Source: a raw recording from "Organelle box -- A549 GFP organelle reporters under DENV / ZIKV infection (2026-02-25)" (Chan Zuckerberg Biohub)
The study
Live A549 human lung adenocarcinoma cells, each well carrying one GFP-tagged organelle marker, were imaged in 3D every 6 h on a spinning-disk confocal in two uninfected wells, a dengue-infected well and a Zika-infected well.

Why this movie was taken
It is one of 9 dengue fields (well C5) for the GOLGA2 marker, collected as an organelle survey and not chosen for an event; companion fields are uninfected (wells A5, B5) or Zika-infected (D5). Left panel: GFP-tagged GOLGA2, a Golgi marker, as a maximum projection that may not span the full cell depth, reduced in size, gamma 0.7, fixed contrast; the brightest parts can saturate. Right panel: label-free phase of the same field, one plane. Only a minority of cells on this plate appear to carry the tag, and no channel reports which cells are infected. Four frames at 0, 6, 12 and 18 h after the first; filming began a few hours after virus addition, dose not given. 0.352 µm per pixel. Cells can move, divide or detach unseen between frames. No correction for bleaching, drift or focus. Fields of one well may overlap and are not independent replicates.

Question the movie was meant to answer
Do the Golgi marker's distribution and brightness, and the cells' shape and number, change over 18 h in a dengue-exposed well, and if so how?

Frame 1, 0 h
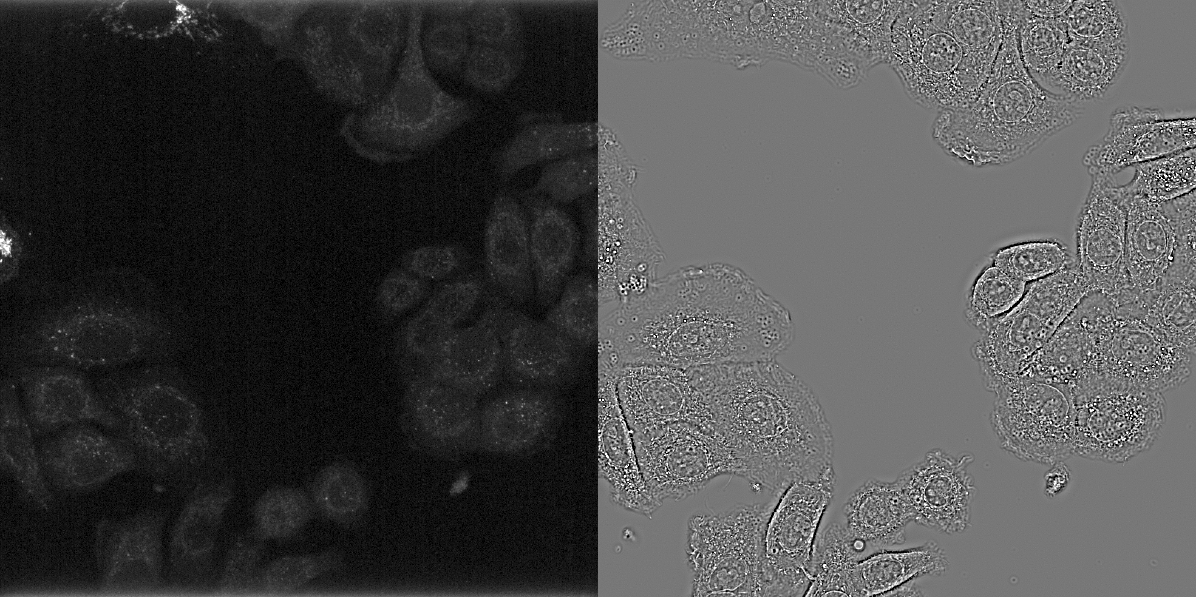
GOLGA2 (GM130) is a matrix protein on the cytoplasmic face of the cis-Golgi, where it helps tether vesicles arriving from the ER and link stacks into a ribbon. In interphase cells, dynein normally gathers that ribbon beside the nucleus along microtubules. Dengue depends on this pathway: in other work, it replicates on remodelled ER membranes, and its particles then cross the Golgi, where their glycans are trimmed and furin cleaves prM. The movie asks whether virus exposure alters the Golgi or the cells carrying it.

At this early stage the A549 cells look largely healthy. They sit in flat epithelial islands with intact nuclei, visible nucleoli and broad lamellae facing open substrate, which leaves room to spread or divide. A pair of smaller, thicker cells lies at one island's edge, and only a small compact body nearby suggests a dying cell or fragment.

Two cells, both cut by the field edge, carry strong GOLGA2: one as a dense cluster, the other as a looser spread of elements. The remaining cells show faint cytoplasmic haze and fine puncta around darker nuclei, which could be weak tag expression or autofluorescence from lysosomes and mitochondria. Which cells are infected is unknown, so the scattered Golgi cannot be attributed to dengue.

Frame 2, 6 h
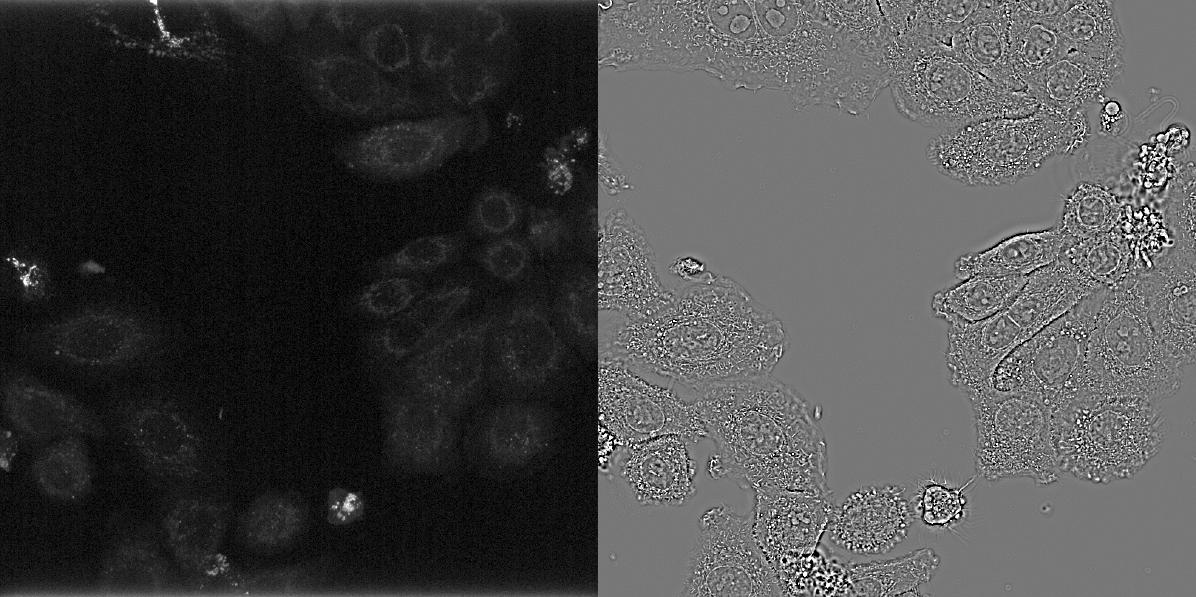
Over these six hours some A549 cells died while most neighbours stayed attached. Clumps of shrunken, granular, blebbed material now sit at the island edges, including where two thick, elongated cells had topped the right island. One cell at the lower edge of the gap has pulled in from a spread shape, leaving thin retraction fibres. It is probably apoptotic, since coarse bright granules fill it, although mitotic cells also round up. The fluorescence in these dying bodies is more likely condensed cytoplasm and autofluorescence than new GOLGA2. This is early for dengue: in other work on A549 cells, a virus-induced stress mark (phosphorylated eIF2α) was detected from 24 h after infection (PMC2045667). Handling or light stress are alternatives, but three uninfected fields at this time show no comparable corpse clusters, so stress shared across the plate is a weaker explanation than something particular to this well.

In the two strongly tagged cells, the Golgi persists. The left cell, now further into view, shows branched ribbon-like strands plus puncta, so its earlier dense cluster was partly a cropped view. The upper cell keeps a bright strand, lying between two nuclei, with scattered elements. Neither shows clear new dispersal.

The small, thick pair has flattened and lengthened, as daughters respreading after division might, though no division was seen.

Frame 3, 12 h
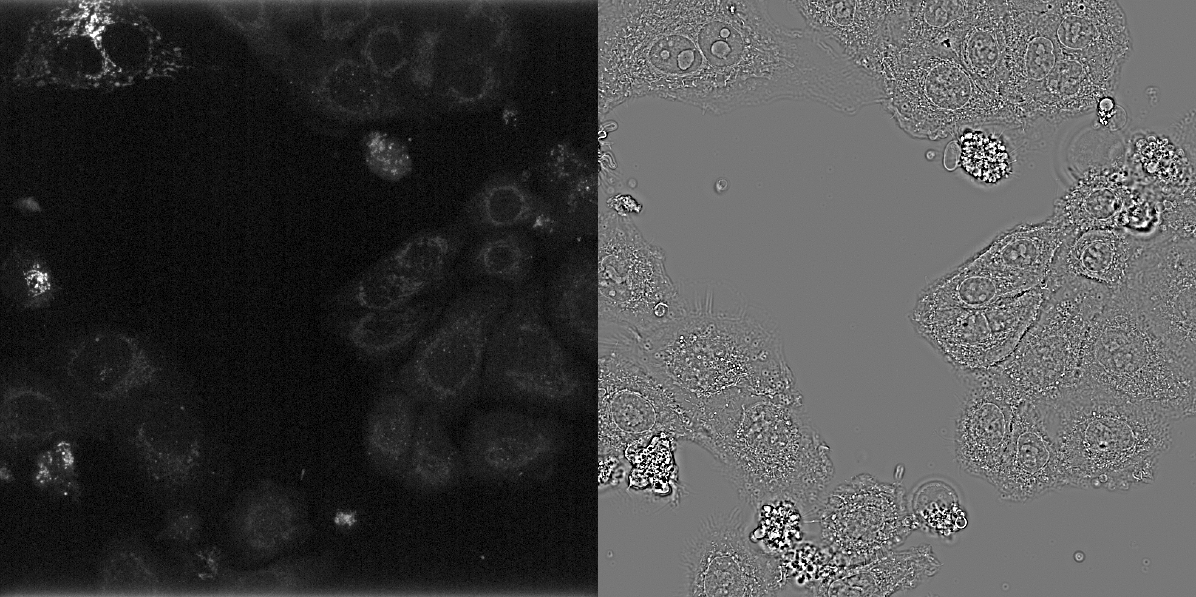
Cell death continues while surviving cells spread and apparently divide. The broad cell below the upper island has collapsed into a rounded, granular body with clear blebs, and at least two cells at the lower left and bottom have also shrunk into granular masses. All were only faintly fluorescent before. Two brightened two- to threefold as they collapsed, again fitting condensed contents or autofluorescence, but the bottom one stayed dim, so brightening does not accompany every death. The cell that rounded by 6 h was dying, not dividing: it is now a smaller clump with a ballooned membrane, probably swelling after membrane failure. A larger thin balloon, roughly 20 µm across, bulges beside the older corpses of the right island, so several corpses may be reaching this stage.

In the right island, two narrow cells occupy the place of one broader cell, probably daughters of an unseen division, so growth has not stopped.

The upper tagged cell has moved into view. A strand of GOLGA2 still runs between its two nuclei, probably in one binucleate cell, and opens into a dense mass at one end of that cleft, with puncta around both nuclei; its earlier scatter was partly cropping. The left cell's Golgi is now a compact, beaded cluster, possibly mild fragmentation. Neither change can be tied to dengue without infection readout.

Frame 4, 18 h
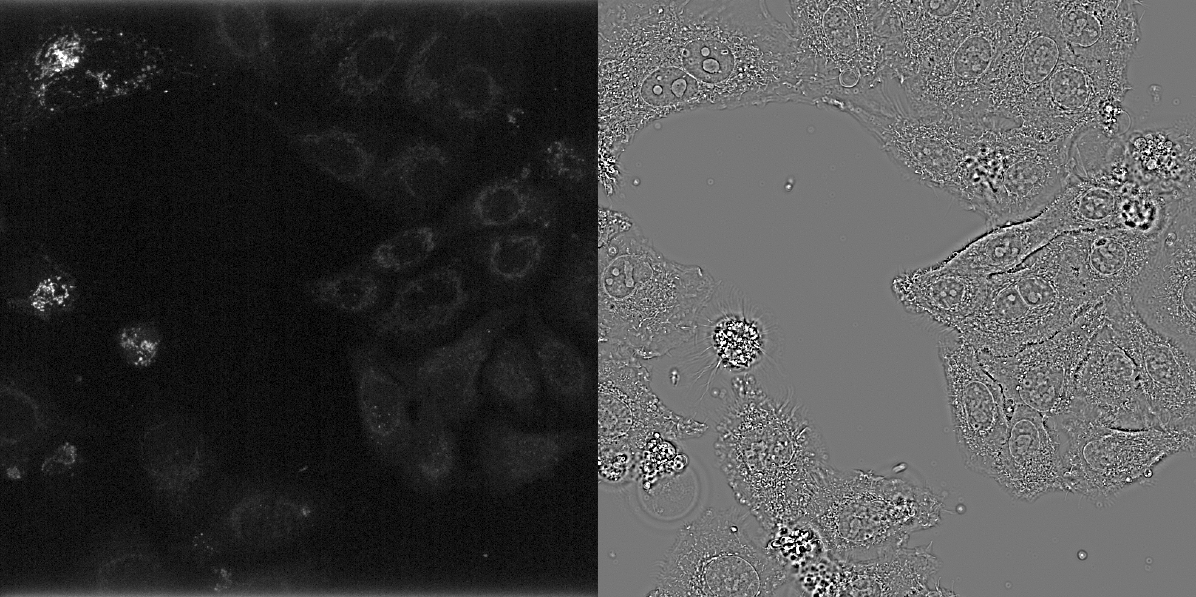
Death continues beside active spreading. The broad, faintly fluorescent cell at the edge of the left island has rounded into a granular ball, leaving fine retraction fibres. Its signal brightened as it rounded, again fitting condensed contents or autofluorescence. An older corpse at lower left now carries a thin ballooned membrane, probably late loss of membrane integrity. The ballooned corpse at the lower edge of the gap has gone: a flattened neighbour now reaches toward its site and carries one small granular, bright remnant, so the rest detached, lysed or was engulfed.

The upper island's cells have advanced into the gap, and two flattened cells now surround the granular corpse at its edge. Its fluorescence has fallen about fivefold; neighbours may have crawled beneath it or engulfed it, which one phase plane cannot settle. In the right island, two narrower cells stand where one broad cell was, probably another unseen division.

In the upper tagged cell, the paired nuclei have turned, and the main GOLGA2 mass still sits at one end of the cleft between them. The strand through the cleft is largely lost, leaving a smaller detached piece toward the other end and scattered puncta, so the ribbon has probably broken there. The left cell's Golgi remains beside its nucleus but has opened into separate beads, its largest connected piece falling from about 83% to 39% of the bright area. Two cells cannot show a dengue effect; migration, stress or tag overexpression could do the same.

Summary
GM130 (GOLGA2) marks the cis-Golgi, which receives ER cargo and is normally held beside the nucleus by dynein on microtubules. Dengue particles need this route to mature, so infection could plausibly disturb it. At 0 h the A549 islands looked largely healthy, and only two cells, both cut by the field edge, carried strong GOLGA2. By 6 h some cells had become granular, blebbed corpses, and more collapsed at 12 and 18 h, several but not all brightening as they condensed. The survivors kept spreading: the right island pushed a leading tip into the gap, narrow cell pairs at 12 and 18 h suggested unseen divisions, and by 18 h flattened cells surrounded a corpse at the upper island's edge. The upper tagged cell, with two nuclei visible from 6 h, held a GOLGA2 strand between them, joined at 12 h to a dense mass at one end of the cleft; by 18 h the mass remained but the strand was largely lost, leaving a detached piece. The left cell's Golgi stayed beside the nucleus, compact at 12 h and more open and beaded at 18 h.

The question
Partly. Cell shape and fate clearly changed: stepwise rounding and death at 6, 12 and 18 h alongside spreading and probable division. Cell-covered area, corpses included, rose from about 54% to 66% of the field. In three uninfected fields it rose by 22 to 27 percentage points, with dividing cells and few corpses; a second field of this dengue well also had many corpses and barely gained cover (64% to 68%). The death is therefore commoner in this well than in the controls viewed, but one well cannot separate dengue from a well effect. Net cell number is uncertain because cells cross the field edges and divisions were unseen. Golgi distribution changed in both tagged cells, but neither lost its Golgi or dispersed it completely. Most tagged cells in two uninfected fields kept compact clusters or crescents by the nucleus, yet the scatter here was present at 0 h and two cells are too few. Brightness cannot be judged, given cropping at 0 and 6 h, saturation, possible bleaching and fluorescent corpses. Whether dengue caused any of this is not answered, because infection is unmarked.

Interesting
1. Corpses at the lower edge of the gap and beside the right island (by 12 h) and at lower left (by 18 h) carried thin ballooned membranes after becoming granular; the first was gone by 18 h save a small remnant. This could be secondary necrosis after apoptosis, in which blebbing cells go on to balloon in other cell types (PMC5216131), or another lytic death. I am confident of the sequence but not the pathway. Annexin V, a membrane-impermeant DNA dye and caspase inhibition, imaged every few minutes, would separate them.

2. The granular corpse at the upper island's edge at 12 h was surrounded by flattened cells at 18 h, and its fluorescence had fallen about fivefold. Airway epithelial cells can engulf apoptotic cells (PMC7448217), so neighbours may be doing so here, which could also deliver viral material. Confidence is low to moderate, as cells may simply lie beneath it. A membrane dye with z-stacks and a pH-sensitive corpse label would test this.

3. The upper tagged cell lost the GOLGA2 strand between its nuclei while keeping its main Golgi mass. Diffuse or expanded GM130 has been reported in dengue-infected Vero and BHK-21 cells at 48 h (PMC8648732), but nuclear turning, stress or tag overexpression could also break a ribbon. Confidence in a dengue link is low. GM130 antibody with dengue NS3 or dsRNA staining across many tagged cells could decide. The faint perinuclear rings in weak cells are no such sign: they were present at 0 h and in uninfected wells.

